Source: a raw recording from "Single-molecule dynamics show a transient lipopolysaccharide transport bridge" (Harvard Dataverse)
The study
The authors label one subunit (LptA, B, C, D or E) of the machine that carries LPS from the inner to the outer membrane of bacteria (inferred to be live Escherichia coli) and follow single molecules by TIRF microscopy, which lights only the side of each cell next to the coverslip. Some recordings are fast, for tracking; others are slower, for spot lifetimes.

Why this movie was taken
It is one of many recordings collected to measure how long spots last. Grey is fluorescently labelled LptC, the inner-membrane-anchored subunit (tag and dye unknown). Cells are untreated, with no stimulus during the movie; outlines are not shown. Exposure is 500 ms with dark gaps; the 150 frames are unevenly spaced (1.05-2.62 s, mean 1.26 s), covering 0-188.4 s of a 239 s recording. The view is a spot-rich 30.7 µm square, 0.080 µm per pixel after 2x enlargement, lightly smoothed, static background subtracted, fixed contrast (brightest objects saturate), no bleach or drift correction. Spots can also vanish by bleaching, blinking or leaving the lit zone; some may be dye on the glass.

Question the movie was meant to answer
How long do individual LptC spots stay visible in one place, and do they move, appear or disappear?

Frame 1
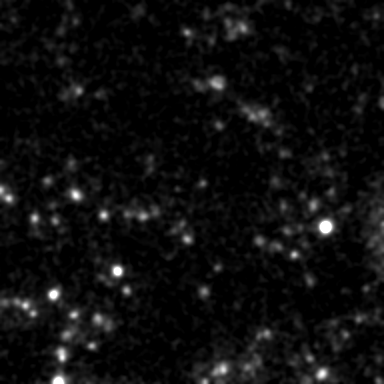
LptC sits in the inner membrane of the bacterium, held by a single transmembrane helix, with its folded domain in the periplasm, and forms a stable complex with LptB2FG (PMC6744409). In work on E. coli, the ATP-driven transporter LptB2FG lifts newly made LPS out of the inner membrane and passes it to LptC, then along LptA to LptD/E, which inserts it into the outer surface. LptC is thus the first periplasmic link of a protein bridge between two membranes. An LptC outside a bridge should diffuse in the fluid inner membrane, whereas one joined through LptA to LptD/E should be tethered to the much less mobile outer membrane. How long LptC stays in one place may therefore report how long bridges last, once bleaching and blinking are accounted for.

At the start, LptC gives many compact spots. A 500 ms exposure would smear fast diffusers, but a molecule slower than roughly 0.05 µm²/s would move less than one spot width, so these LptC may be slow as easily as bound. Several spots line up in rows about 2 µm long, consistent with sites spread along single cells. Fainter hazy patches could be mobile LptC or molecules deeper in the cell. The few saturated spots may be several LptC together or dye on glass. One frame cannot yet separate bound from slow molecules.

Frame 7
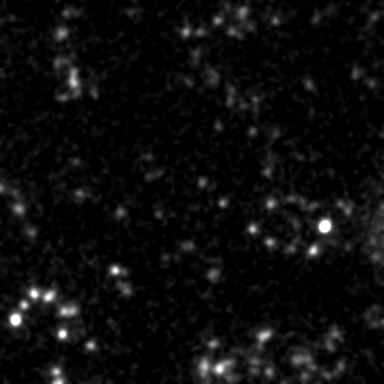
LptC is splitting into two behaviours: most molecules seem to wander or come and go, while a few hold their place. Of 56 bright spots at 0 s, about 15 have a spot at the same place one exposure later and 9 at 7 s, where roughly 4 would match by chance. Among the crowded spots at lower left, the pattern is rebuilt at almost every exposure, and a very bright spot near its centre at 6 s is gone by 8 s. Bleaching alone cannot explain this, because new spots also appear; LptC is probably moving along the inner membrane or around the cell into the lit zone, with some blinking.

Against this turnover, an LptC spot at the lower edge of that cluster stays in place for all 8 s, as does a brighter one above the cluster, while its dimmer neighbour shifts by a few tenths of a micrometre. Another settles at the cluster's left edge by 1 s and remains. These are candidates for bridge-bound LptC, though glass-stuck dye could look the same, especially the unchanging saturated spot.

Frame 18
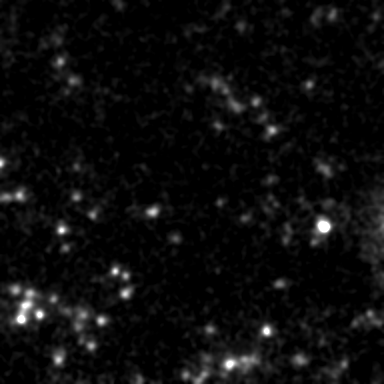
LptC keeps exchanging within apparently fixed cell boundaries, while a small fraction stays put much longer. In the elongated region above the centre of the field, signal reappears repeatedly along the same diagonal, probably marking one long cell or two end to end. The membrane would confine LptC there while it diffuses.

At that region's lower end, an LptC spot appears by 10 s and remains in place through 21 s, with varying brightness. This resembles capture by a slow partner, though unblinking could look the same. The two spots noted earlier, above and at the lower edge of the crowded cluster, have now held for 21 s.

Other stays end: a spot left of the saturated one holds until 16 s, then is lost by 21 s, and the cluster's left-edge candidate is gone by 13 s, so it was not lasting. Release from a bridge or bleaching could explain either loss.

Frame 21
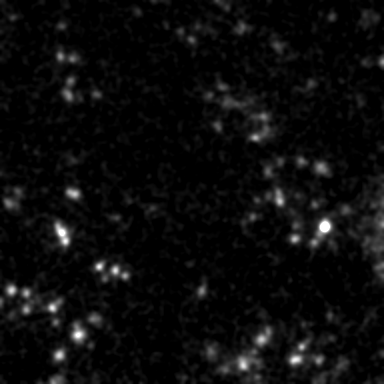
LptC keeps exchanging quickly in most places, while a few molecules stay where they were, so the short-lived and long-lived populations remain distinct. In the crowded lower-left cluster, three bright LptC spots are lost within one frame interval, by 23 s. A very bright one at the cluster's left edge at 23 and 24 s is then gone by 25 s. New spots replace them, which favours mobile LptC passing through the lit zone, with some blinking, over bleaching alone.

The LptC spot above the cluster has now held for 25 s. Its dimmer neighbour keeps its place over this interval, and a third spot appears beside them by 23 s and stays. That is consistent with another LptC joining a bridge, but three frames are too few to tell. The lower-edge spot also persists, though its shape varies.

The candidate at the elongated region's lower end dims at 23 s and is no longer distinct by 24 s, a stay of roughly 13 s; release, bleaching or blinking could have ended it.

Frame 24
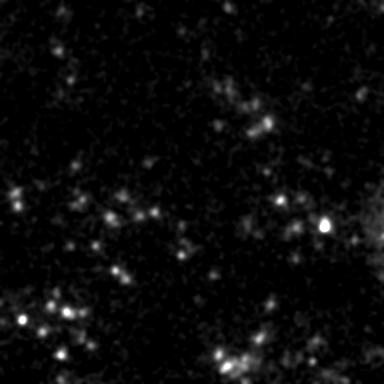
LptC continues to exchange through the lit zone while a few molecules stay held, and the spots above the crowded cluster now show both fates side by side. The central LptC spot keeps its position through 29 s. The neighbour nearer the cell-dense left fades into a hazy, slightly displaced signal by 28 s and is gone by 29 s, which could be release into the mobile pool, though bleaching with a passing molecule would look similar. The other neighbour stays nearly fixed but brightens sharply at 27 and 28 s, then dims. A second LptC passing within the same unresolved spot could do this, as could dye fluctuation, so brightness is a poor guide to binding.

The cluster's lower-edge LptC also persists, broadening at 28 s, perhaps as another molecule comes close. At the cluster's left, a bright LptC spot appears at 28 s and remains at 29 s, a possible new capture. A row of spots sharpening above by 29 s again favours arrival or unblinking over bleaching alone.

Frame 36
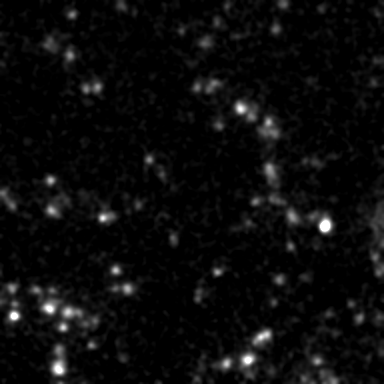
LptC's two longest stays both continue to 44 s while mobile molecules keep exchanging around them. The central LptC above the crowded cluster remains at the same site. Its neighbours change on nearly every side, so it is held independently of that traffic, consistent with tethering through a bridge, though dye on glass could still mimic this.

The cluster's lower-edge LptC dims sharply for one exposure at 39 s, then is back at full brightness at the same place by 40 s and unmoved at 44 s. A dip that short with no displacement looks like dye fluctuation or a blink, not release, and shows that one dark exposure should not be counted as the end of a stay.

The capture at the cluster's left lasts from 28 to 39 s; by 42 s the signal is displaced by about 0.5 µm. A second spot beside it at 37 s makes replacement as plausible as release and movement. Farther up, another LptC holds one site from 32 to 44 s, a new bridge candidate.

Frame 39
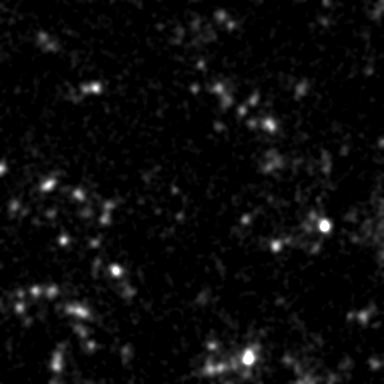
LptC keeps its longest-lived site while the neighbouring molecules come and go. The central spot above the crowded cluster holds through 48 s and ends brighter, so it has not yet lost its dye or its anchor. Tethering to the outer membrane through a bridge fits, and so does dye on glass.

Its neighbour toward the centre of the field fades by 46 s, reappears bright at nearly the same place at 47 s, then turns hazy. That could be blinking of one LptC or a second LptC visiting. Either way, a single dark frame is not proof of release.

In the cluster, a very bright signal at 46 and 47 s collapses to a dim spot by 48 s, about 0.2 µm away. Several mobile LptC briefly overlapping would explain this, but bleaching of a few dyes is possible too.

Two other LptC signals hold their sites from 44 to 48 s with changing brightness: one in the elongated region, one near the lower edge of the field. Both are bridge candidates, though only over four frames.

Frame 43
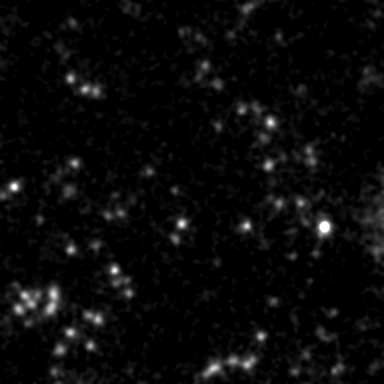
LptC shows one stay ending while new ones begin, and the mobile pool keeps refilling the lit zone. Near the lower edge of the field, a bright signal that has stood at one place since about 36 s stays until 52 s, then by 53 s is dimmer, elongated and displaced by roughly half a micrometre. This could be release into the membrane, or dye loss exposing neighbouring LptC. So bright a signal probably held more than one molecule.

Left of the saturated spot, an LptC appears at full brightness at 49 s and stays within a fraction of a spot width through 53 s, a clear new capture or unblinking. The central LptC above the crowded cluster still keeps its site at 53 s. It looks double at 49 s, with a second molecule visible beside it at 52 s, so passing LptC contributes to its flicker. The elongated region's candidate also holds, now for about 9 s. Toward the centre of the field, another LptC appears by 51 s and stays through 53 s.

In the cluster, a very bright signal at 51 s is gone by 52 s, yet many more spots crowd its left side by 53 s. That favours arrivals and unblinking over bleaching alone.

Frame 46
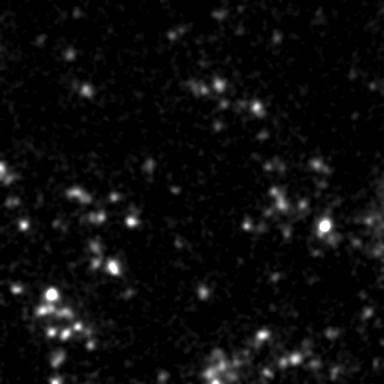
LptC at the longest-held site now appears to have company. The central spot above the crowded cluster keeps its place through 57 s but becomes brighter and elongated from 54 s, with two maxima almost resolved at 56 s. A second LptC has probably arrived within a few tenths of a micrometre and stayed about 3 s, longer than the earlier passing visits. Adjacent bridges could explain this, but so could a slow mobile neighbour or an unblinking dye.

Up and toward the centre from it, another LptC holds one site from 54 to 57 s while two adjacent molecules vanish, a new capture candidate. LptC above the row near the lower edge also keeps its place throughout. That row, linear at 54 s, breaks into a scattered patch by 56 s, consistent with mobile LptC.

In the cluster, a saturated signal appears only at 57 s. Overlapping molecules could produce it; one frame does not show binding.

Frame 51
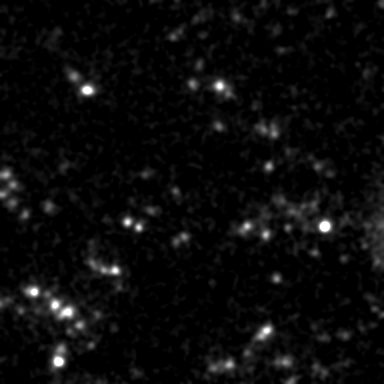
LptC at the longest-held site stays put while its companion roams, so my suggestion of adjacent bridges there now looks unlikely. The central spot above the crowded cluster holds through 63 s. Beside it the extra signal curves away at 59 s, spreads at 61 s, becomes a separate spot at 62 s and trails off as a faint chain at 63 s, as mobile neighbours would.

Other stays end. A bright LptC toward the lower end of the elongated region dims at 59 s and is gone by 61 s. The candidate up and toward the centre weakens after 59 s, and two spots flank its site by 63 s; bleaching or release could explain either loss.

Other holds continue. The LptC left of the saturated spot has now stayed for 14 s, and one at upper left, at its site since about 38 s, survives nearly fading at 59 s. Brightness can thus fall almost to nothing without LptC leaving. Below the cluster, a bright signal stays close to one place from 59 to 63 s, bright enough to be several molecules. The cluster's saturated signal is gone by 58 s, which fits transient overlap better than binding.

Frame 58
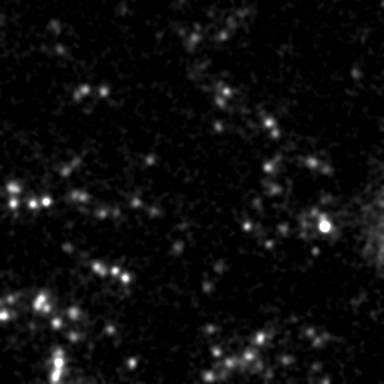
LptC is still held at the longest-lived site, while one of the other oldest stays ends. The central LptC above the crowded cluster keeps its place through 72 s. One neighbour recurs at nearly one position from 63 to 71 s, and another stays from 70 to 72 s. This aligned row probably marks one cell with several tethering sites, so not all of its neighbours are simply roaming, as I suggested at 63 s; repeated visits or blinking remain possible.

The cluster's lower-edge LptC, in place since the start, flickers at 66 s, dims at 68 s and is lost by 69 s, apart from a faint trace at 72 s. That is a stay of about 68 s, ended by bleaching, blinking or release. The LptC left of the saturated spot keeps its site throughout and has now held for 23 s, a stronger bridge candidate than stays of a few frames. Signal below the cluster persists but stretches and brightens, so several LptC probably share that cell.

Elsewhere exchange stays fast: a bright pair near the centre-left loses one member by 64 s and the other by 66 s, while several LptC spots appear along the left row between 71 and 72 s, again favouring arrival or unblinking alongside bleaching.

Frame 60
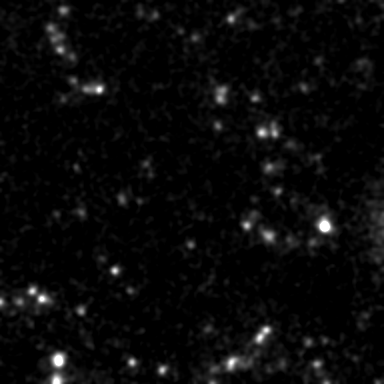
LptC has now lost both companions of the longest-held molecule, so my suggestion at 72 s of several stable tethering sites along that row is weakened. The central spot above the crowded cluster keeps its site through 75 s. Its outer neighbour disappears by 73 s, while the inner one spreads into a curved signal and is gone by 75 s, more like mobile or briefly held LptC.

Along the left edge, several bright LptC spots dim at 73 s and almost all vanish by 75 s. Escape from the lit zone, bleaching and blinking could all contribute. Elsewhere the pool refills: at upper left, LptC spots form a curved chain about 3 µm long around one that barely moves.

The LptC below the cluster and the one well left of the saturated spot both hold. A new LptC near the lower edge appears at 73 s and stays, a possible capture. In the cluster, a saturated signal at 73 s gives way to two spots, consistent with overlapping molecules separating.

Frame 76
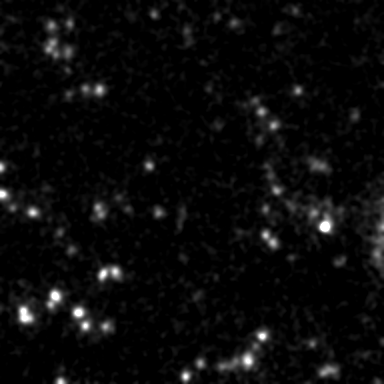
LptC at the longest-held site stays put through 95 s, while two other long stays end and a new one begins. The central LptC above the crowded cluster keeps its place as neighbours rearrange. One about 1 µm to its left is present at 89, 91 and 95 s, a possible new capture.

The LptC left of the saturated spot, in place since 49 s, is still at full brightness at 94 s and gone by 95 s, a stay of about 45 s lost in one step, as expected of a single molecule. Before it goes, another LptC appears about 1.6 µm away at 81 s and then keeps its site to within about 0.05 µm through 95 s, so a second molecule is held close by. Below the cluster the bright signal disappears at 81 s and is back by 84 s. Release, bleaching or blinking fits each loss, and the quick return favours blinking or replacement there.

Within the cluster, LptC signal falls to about half its usual level at 81 s yet is strong by 95 s. LptC along the left row and around the saturated spot is not dimmer at 81 s, which argues against a focus change, so mobile LptC probably left and re-entered the lit zone, with some unblinking.

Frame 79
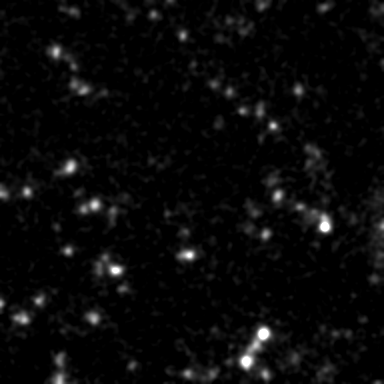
LptC turns over quickly in the crowded cluster while a few molecules elsewhere hold their sites, so exchange and retention again run side by side. The central LptC above the cluster keeps its place through 99 s. Its left neighbour dims by 96 s and is only a diffuse smear by 99 s, so the possible capture I noted at 95 s was at best brief. A third spot beside them shows only at 96 s, like a passing mobile molecule.

In the cluster, the brightest upper LptC spot dims and is gone by 98 s, and the bright pair at the left splits into dimmer spots, suggesting overlapping molecules separating, with some bleaching.

Near the lower edge, LptC brightens at two places about 2.4 µm apart, with signal filling the line between them. The upper peak wanders by more than half a micrometre in these four exposures, whereas the LptC left of the saturated spot moves less than 0.1 µm. The bright pair therefore looks like mobile LptC gathering toward the two ends of one rod-shaped cell, not like two tethered molecules. An isolated LptC upper right of the elongated region also holds, whereas another above and right of the cluster vanishes after 97 s, through release or bleaching.

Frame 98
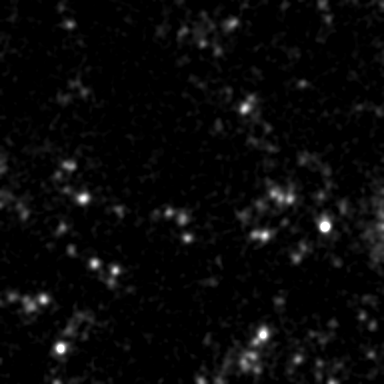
LptC at the longest-held site has now stayed for two minutes, while most molecules around it have been replaced. The central spot above the crowded cluster keeps its position through 123 s, peaking in brightness near 111 s and then dimming without leaving. That fits one tethered LptC with passing or briefly co-bound neighbours. Successive molecules using one site, or dye on glass, remain possible.

The LptC left of the saturated spot that arrived at 81 s is in place in every exposure, and at 123 s a second appears about 1 µm beside it. At upper left, by contrast, the LptC held since 38 s is lost after 105 s.

Near the lower edge, the upper signal stays bright but shifts along the cell, while the lower one is lost at 102 s, returns by 105 s and comes and goes over about 1 µm until 123 s. That suits a shared pool of mobile LptC moving between the ends of one cell better than two fixed sites.

In the cluster's lower-left part, several bright LptC spots crowd together at 119 s and fewer remain by 123 s, so the mobile pool is still being replenished. The isolated LptC upper right of the elongated region is lost after 103 s; from 109 s a dimmer one holds about 0.6 µm away through 123 s.

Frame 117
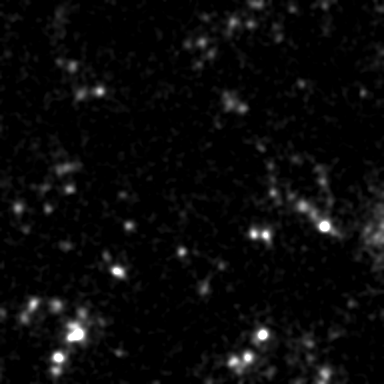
LptC is being kept at several sites in parallel while mobile molecules pass between them. The central LptC above the crowded cluster keeps its site through 147 s; its left neighbour smears out at 134 s, and a second molecule lies just beside it at 143 s, so visitors still change around it. Left of the saturated spot, two LptC about 0.9 µm apart hold together for 24 s, the right one having been there since 81 s, with a third in line only at 139 s. Each keeps its position to about 0.05 µm, which suggests two tethering sites, possibly in one cell.

Near the lower edge, signal persists at the upper place but with about twice that positional scatter, while signal below it ranges over about 1 µm and becomes a chain at 143 s, favouring several mobile LptC in one cell.

Two new holds appear by 134 s. One, upper right of the central site, stays but dims by 147 s. The other, within the cluster, rises from two dim spots at 133 s to a saturated signal at 134 s and then changes shape, so it probably contains several LptC. Unlike earlier one-frame flashes there, it persists for 13 s, through co-capture, crowding or slow clustering.

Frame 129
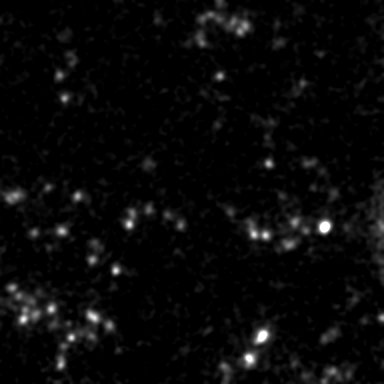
LptC is lost from its multi-molecule site in the crowded cluster while several single sites hold. The saturated signal there stays until 151 s, shrinks by 152 s, becomes two adjacent spots by 154 to 158 s, and only dim, scattered spots remain by 162 s. Gradual separation and loss suggest several LptC sharing a small area, then drifting apart, being released or bleaching, rather than one stable assembly. LptC then refills the cluster's left side at 159 and 162 s, so mobile molecules still arrive or unblink.

The central LptC above the cluster keeps its site through 162 s. A neighbour about 0.9 µm away holds from 152 to 157 s and is gone by 159 s. The LptC upper right of it brightens to 157 s, then dims in place, and the pair left of the saturated spot still holds. All remain bridge candidates.

Near the lower edge, LptC signal stays at both ends of the same cell about 2 µm apart, but both peaks wander by more than half a micrometre, several times more than the central LptC does. Crowded, mobile LptC explains this better than a fixed molecule at either end.

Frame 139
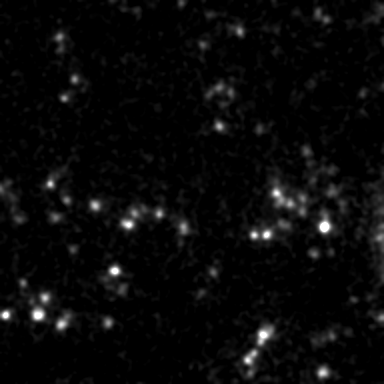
LptC is held at several sites through 174 s while the mobile pool keeps being redistributed around them. The central LptC above the crowded cluster keeps its place; its elongation at 164 and 168 s, followed by a rounder spot at 171 s, suggests close visitors that left. The LptC upper right of it has now stayed about 40 s. Of the pair left of the saturated spot, the left member has held about 50 s and the right one about 93 s. Another at upper left also holds throughout. These long stays fit tethering, though they set only lower limits.

Near the lower edge, a streak joins the upper and lower signals at 171 s, then breaks up by 172 s. Mobile LptC moving along one cell's membrane could blur this way, and the wandering of both peaks supports a shared mobile pool in that cell.

In the cluster, many spots thin to a few by 168 s. At its left edge, LptC present at 164 s drops out, then is back at nearly the same place by 169 s and stays to 174 s, as blinking or recapture would produce.

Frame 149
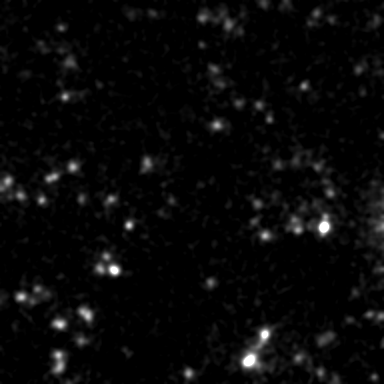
LptC loses one of its longest-paired holds while the other tethered candidates persist. Left of the saturated spot, the two LptC followed as a pair since 123 s last until 185 s, when a third lies in line; by 187 s only the right member, in place since 81 s, remains. The left one goes within a single interval after about a minute, as a single molecule would, and without its partner, which suggests each is held independently, though release, bleaching and blinking are indistinguishable here.

The central LptC above the cluster keeps its site through 187 s. Neighbours to its left form a chain by 177 s, clear by 185 s and return at 187 s, as mobile molecules would. The LptC upper right of it has now held for about 53 s.

Near the lower edge, the lower signal fades at 177 s, recovers by 181 s and outshines the upper one at 183 and 185 s, while the upper peak ranges over about 1 µm. Signal trading between the two ends of one cell fits several mobile LptC, not two fixed molecules.

In the cluster, the brightest LptC is lost by 178 s; the left-edge spot sits about 0.7 µm inward by 177 s, so its return was not lasting capture.

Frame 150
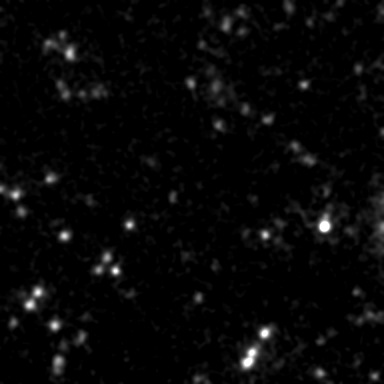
LptC ends the movie as it began, mostly exchanging, with a few molecules held. The central LptC above the crowded cluster is still at its site at 188 s, dimmer but unmoved, and both close neighbours stay too. The dimming could mean an unresolved visitor left, or dye fluctuation. The LptC upper right of it has now held for about 54 s.

Along the row above these, several LptC spots vanish within this one interval while one keeps its site, and a new LptC appears below the row where none was visible. Mobile LptC leaving and entering the lit zone fits this better than bleaching alone. Near the lower edge, the upper LptC holds while the lower site resolves into two spots about 1 µm apart, supporting several LptC there.

Overall, many LptC stay seconds or less, while a minority persist for tens of seconds or more, plausibly in bridges. The central hold spans the movie, but recapture or glass-bound dye remains possible.

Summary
LptC sits in the inner membrane. In work on E. coli, it receives LPS from LptB2FG and passes it through LptA to LptD/E in the outer membrane. LptC joined to that bridge should be tethered, while LptC outside it should diffuse; another inner-membrane protein, TolA, does slow to outer-membrane mobility when a colicin bridges it to outer-membrane proteins (PMC5852019). Over 188 s, LptC showed both behaviours. Most molecules exchanged quickly: away from the lasting sites, only 29% of bright spots had a spot at the same place one frame later, against about 7% by chance. New spots kept appearing to the end while total signal fell by about a quarter, so bleaching contributes but cannot explain the turnover alone. A minority held their sites. The central LptC stayed throughout (0-188 s). Others lasted 0-68 s at the cluster's lower edge, 38-105 s at upper left, 49-94 s, 81-188 s and 123-185 s left of the saturated spot, and about 134-188 s upper right of the central site. A multi-molecule signal in the cluster lasted from 134 s, then split and dispersed by 162 s. These long stays fit tethering but do not prove it.

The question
The movie answers partly. LptC clearly appears, disappears and apparently moves: the cluster is rebuilt from 0 to 8 s, and spots shift or smear at 29, 63 and 171 s. Visible stays run from one exposure to more than 100 s. The steadiest LptC kept their positions to about 0.05 µm, and two were lost from full brightness within one or two exposures (after 94 and 185 s), as single molecules would be. Stays still in progress at the end (0-188, 81-188 and 134-188 s) are only lower limits. Individual bound lifetimes cannot be given. Release, bleaching, blinking and leaving the lit zone look alike, successive molecules can share a site, and crowding and uneven intervals prevent reliable linking. Summed over the movie, the LptC signal traces rod-shaped cells, and the central and paired sites lie on them. Dye on glass beneath a cell remains possible, and the cluster's lower-edge spot lies at the margin of the rods, so it is less secure.

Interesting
1. Long-held LptC can sit close together. Three sites within about 1.6 µm, left of the saturated spot, were occupied in overlapping turns (49-94, 81-188 and 123-185 s). Lasting patches of LptD/E in the outer membrane could recapture LptC; chance could also place them together. Confidence is low to moderate. Two-colour imaging with LptD or LptE would test it. By contrast, a dim spot beside the elongated region recurs at one position from 0 to 188 s but lies off the rods, with no other spot appearing around it, so it is probably dye or debris on the glass.

2. LptC gathered in the cluster from 134 s, then separated by 162 s. This could be neighbouring bridges or chance crowding. Confidence is moderate for several molecules, low for assembly. Sparser labelling, step counting and comparison with simulated random overlap would help.

3. Bright, persistent signal need not mean tethering. Near the lower edge, LptC stayed bright at two places about 2 µm apart in what looks like one rod, yet these peaks wandered 0.1-0.3 µm, two to five times more than fixed sites, with signal streaking between them. Crowded mobile LptC fits best. More broadly, free LptC, LptB2FGC and full bridges may differ in mobility. Confidence is moderate for heterogeneity, low for these identities. Varying the dark intervals would separate bleaching from release, while LptA depletion should shorten bridge-dependent stays.

